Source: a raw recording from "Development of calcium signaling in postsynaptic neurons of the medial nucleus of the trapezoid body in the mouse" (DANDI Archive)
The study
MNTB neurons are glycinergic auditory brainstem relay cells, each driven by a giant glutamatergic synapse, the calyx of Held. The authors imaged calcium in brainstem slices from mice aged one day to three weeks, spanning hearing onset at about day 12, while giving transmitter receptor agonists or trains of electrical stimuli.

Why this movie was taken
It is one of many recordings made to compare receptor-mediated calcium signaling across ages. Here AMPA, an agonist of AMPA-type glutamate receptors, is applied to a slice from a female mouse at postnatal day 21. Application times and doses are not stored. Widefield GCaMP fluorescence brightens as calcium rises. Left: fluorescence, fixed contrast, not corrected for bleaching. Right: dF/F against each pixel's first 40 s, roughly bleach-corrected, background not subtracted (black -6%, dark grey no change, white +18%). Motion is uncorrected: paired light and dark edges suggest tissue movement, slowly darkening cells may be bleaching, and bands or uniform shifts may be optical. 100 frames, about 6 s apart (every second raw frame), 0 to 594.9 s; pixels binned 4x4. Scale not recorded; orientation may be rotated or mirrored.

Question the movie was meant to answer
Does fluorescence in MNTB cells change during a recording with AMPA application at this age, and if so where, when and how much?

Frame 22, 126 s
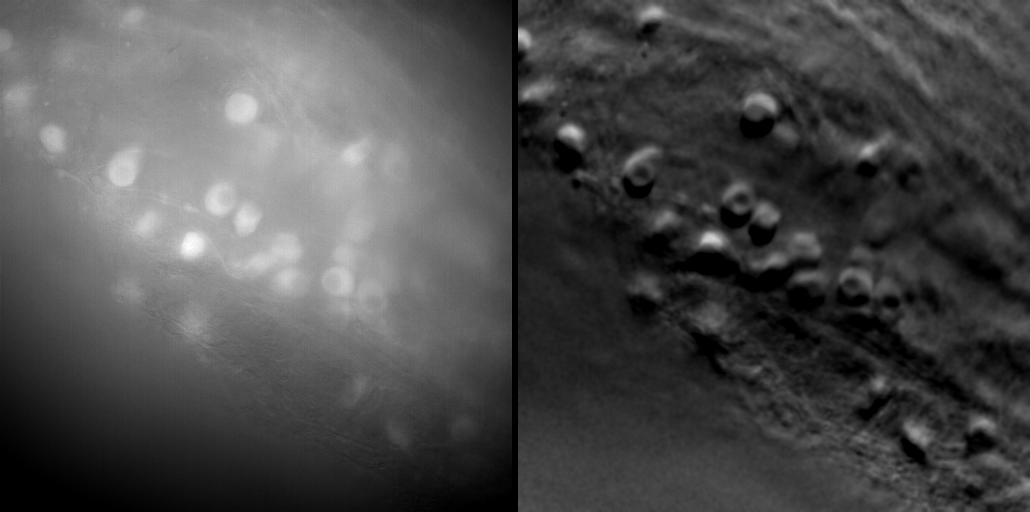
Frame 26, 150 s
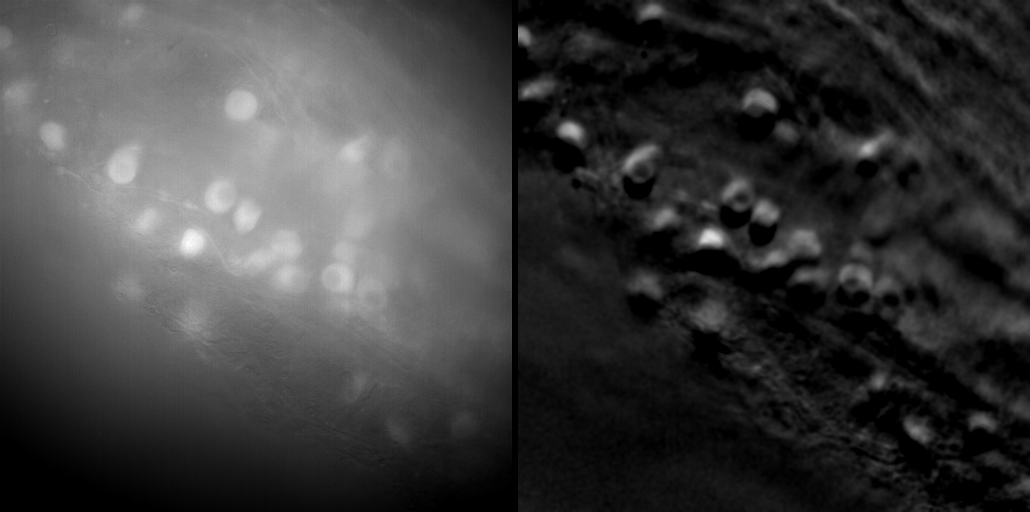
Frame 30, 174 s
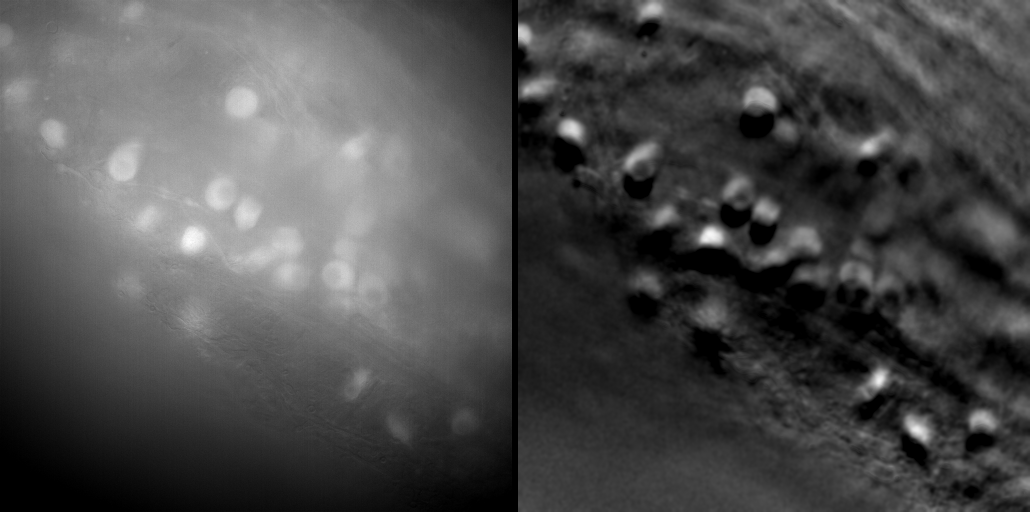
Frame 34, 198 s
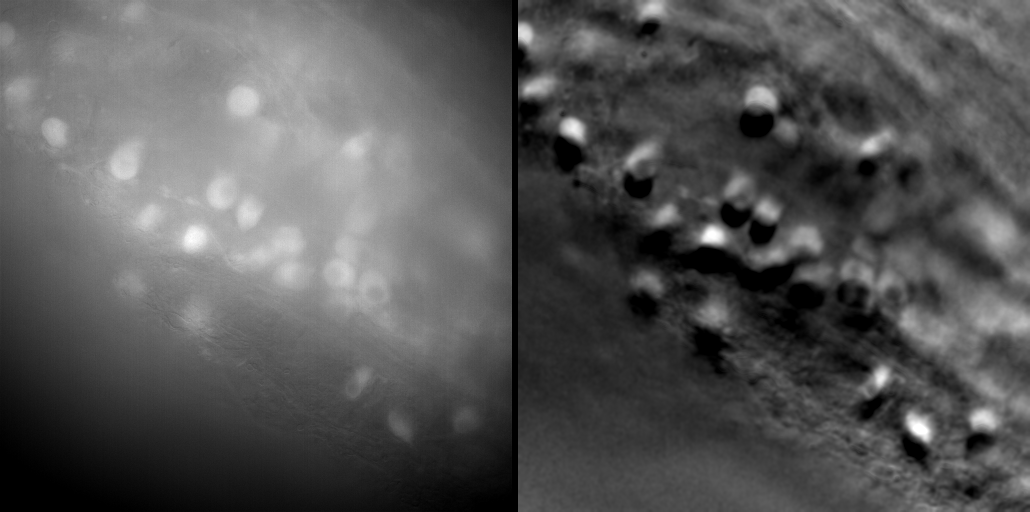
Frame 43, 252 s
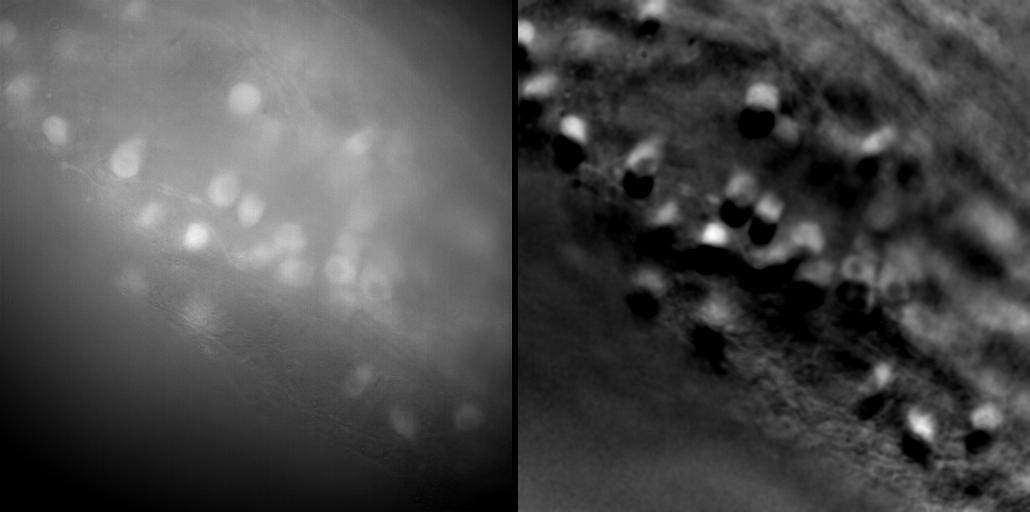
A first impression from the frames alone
Abrupt calcium rise confined to three somata at one end of the field. Frames: between 168 and 174 s the three cells lighten in one sampling step while the drift stays even and nearby fibres keep their sharpness. The notes measure a first-step rise of about 25 to 60% over the surrounding glow, and two cells keep climbing to about 204 s. Knowledge: AMPA-receptor depolarization opens voltage-gated calcium channels, and receptors low in GluA2 also pass calcium. Inference: this is the AMPA response and the only clear cellular calcium event in the movie. It shows that some cells at P21 can still respond.

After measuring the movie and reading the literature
AMPA-timed calcium rise in one corner only
In one brain slice from a three-week-old mouse, recorded during AMPA application, about 8 of 54 detected spots, all clustered at one end of the field, brightened abruptly at about 174 s, while 12 of 13 bright cells checked elsewhere showed no step; the drug link is inferred from timing.

What could not be tested comes first. No application time, vehicle, antagonist or viability movie exists here, so the cause of this event and the reason for the neighbours' silence are inferred.

MNTB neurons relay sound timing, and their calcium response to AMPA shrinks as the mouse matures. The first reader saw three dim cells brighten suddenly in a P21 slice and called it the AMPA response.

The brightening is real. With slow drift removed, the three cells gained 95%, 44% and 40% of their local contrast in one 6 s step at 174 s, about 14 to 40 times the usual step SD. Drift was at most half a pixel, the left field changed 0.1%, and fibre sharpness was stable. One cell peaked at once, another climbed until 204 s, and all faded over minutes.

It is not confined to three cells. A blurred spot and an edge patch rose in the same step, and haze between them followed one frame later. Two tests, one free of local background subtraction, each find 8 of 54 spots, 7 in common, clustered in one corner. Of 13 bright cells elsewhere, 12 showed no step then or later above 7-17% of their contrast; smaller steps and slow rises are not excluded.

An unbiased scan puts the main multi-spot onset at frames 23-33 in this movie and in 3 of 3 other P21 AMPA movies. With the paper's DNQX block, an AMPA response is the likeliest reading (about 85%). Against it: 161 has whole-field brightness jumps nearby, two movies have smaller later clusters at brightness jumps, and a motion jump in the electrical movie also lifts up to 6 of 44 spots. Calcium entry through GluA2-poor receptors or voltage-gated channels is untested.

Why one corner? Bright, calcium-loaded surface neurons that ignore stimulation are known in cortical slices (PMC11232372), and in 253 none of 22 high-contrast spots responded. But in 291, 14 of 24 did, and here brightness does not predict response. Poor cell state is therefore only about 45% likely; another cell group or uneven drug access remain open.

The source paper (PMC13679670) reports the P21 average, 9.1% over 22 animals. What is left as new is a map, from one slice, of responding and silent cells: a caution that averages may mix response size with the number of responders. Binning and frame skipping cannot create the step, though widefield blur shapes the haze. A viability dye and a final high-potassium or ionophore challenge in the same field would settle the silence.

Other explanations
1. Different cell group (another MNTB sector, or periolivary/ventral trapezoid-body glycinergic cells), about 25% for the pattern of silence. For: fusiform, dim, clustered along the tract. Against: round cell C and blurred spots join in; anatomy unknown, untested.
2. Uneven drug access, about 20%. For: clustering at one end. Against: no step in 12 of 13 silent cells through the end of the movie; onset order is not a clean front.
3. Spontaneous or network calcium event or local spreading depolarization, about 10% for the event itself. For: spreads over about 12 s, once. Against: timing shared with 3 of 3 other AMPA movies. No no-drug control exists.
4. Drift, focus or lamp flicker: below 2%. Flicker bands span full rows; the row-normalised count is unchanged.
5. Dilution: out-of-focus glow can hide a small response in the bright somata; only responses above 7-17% of local contrast are excluded.

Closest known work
PMC13679670 (opened), nearest: same data set; AMPA-evoked rises persist but shrink at P21. Left as new: only the within-slice map of responding and silent cells.
PMC11232372 (opened: abstract and matching passages): P8-12 mouse neocortical slices; GCaMP-filled surface neurons do not take part in evoked activity. Same: bright neurons silent in a slice. Differs: cortex, propidium iodide, no AMPA, no MNTB.
PMC8705177 (abstract only): subsets of cultured hippocampal GABAergic neurons with calcium-permeable AMPA/kainate receptors respond to agonists.
PMC4114201 (abstract only): ventral trapezoid-body inhibitory input to MNTB; relevant to cell identity only.

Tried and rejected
Display exponent 1.2: rejected for 1/1.2. Drift, focus, flicker as cause: rejected. Simple drug front: onset order does not sweep. Brightness as a predictor of silence: rho 0.20 main, +0.43 in 291, -0.31 in 253, so no rule. Clustering of responders in 253: not significant (p 0.47), against a general corner pattern; in 291 p 0.0002. One spot (380,384) fell sharply (z -10.8) because its annulus includes cell A. Electrical and P7 movies as controls: unusable. Electrical movie also gives up to 6 of 44 spots at its jump, so the onset scan alone does not exclude motion.
Processing: images are widefield, binned 4x4, every second raw frame, no projection or time averaging. Binning and excerpting cannot create a one-sided step; widefield blur can create the haze and hide small responses; 6 s sampling limits onset order; the 8-bit display was inverted approximately.

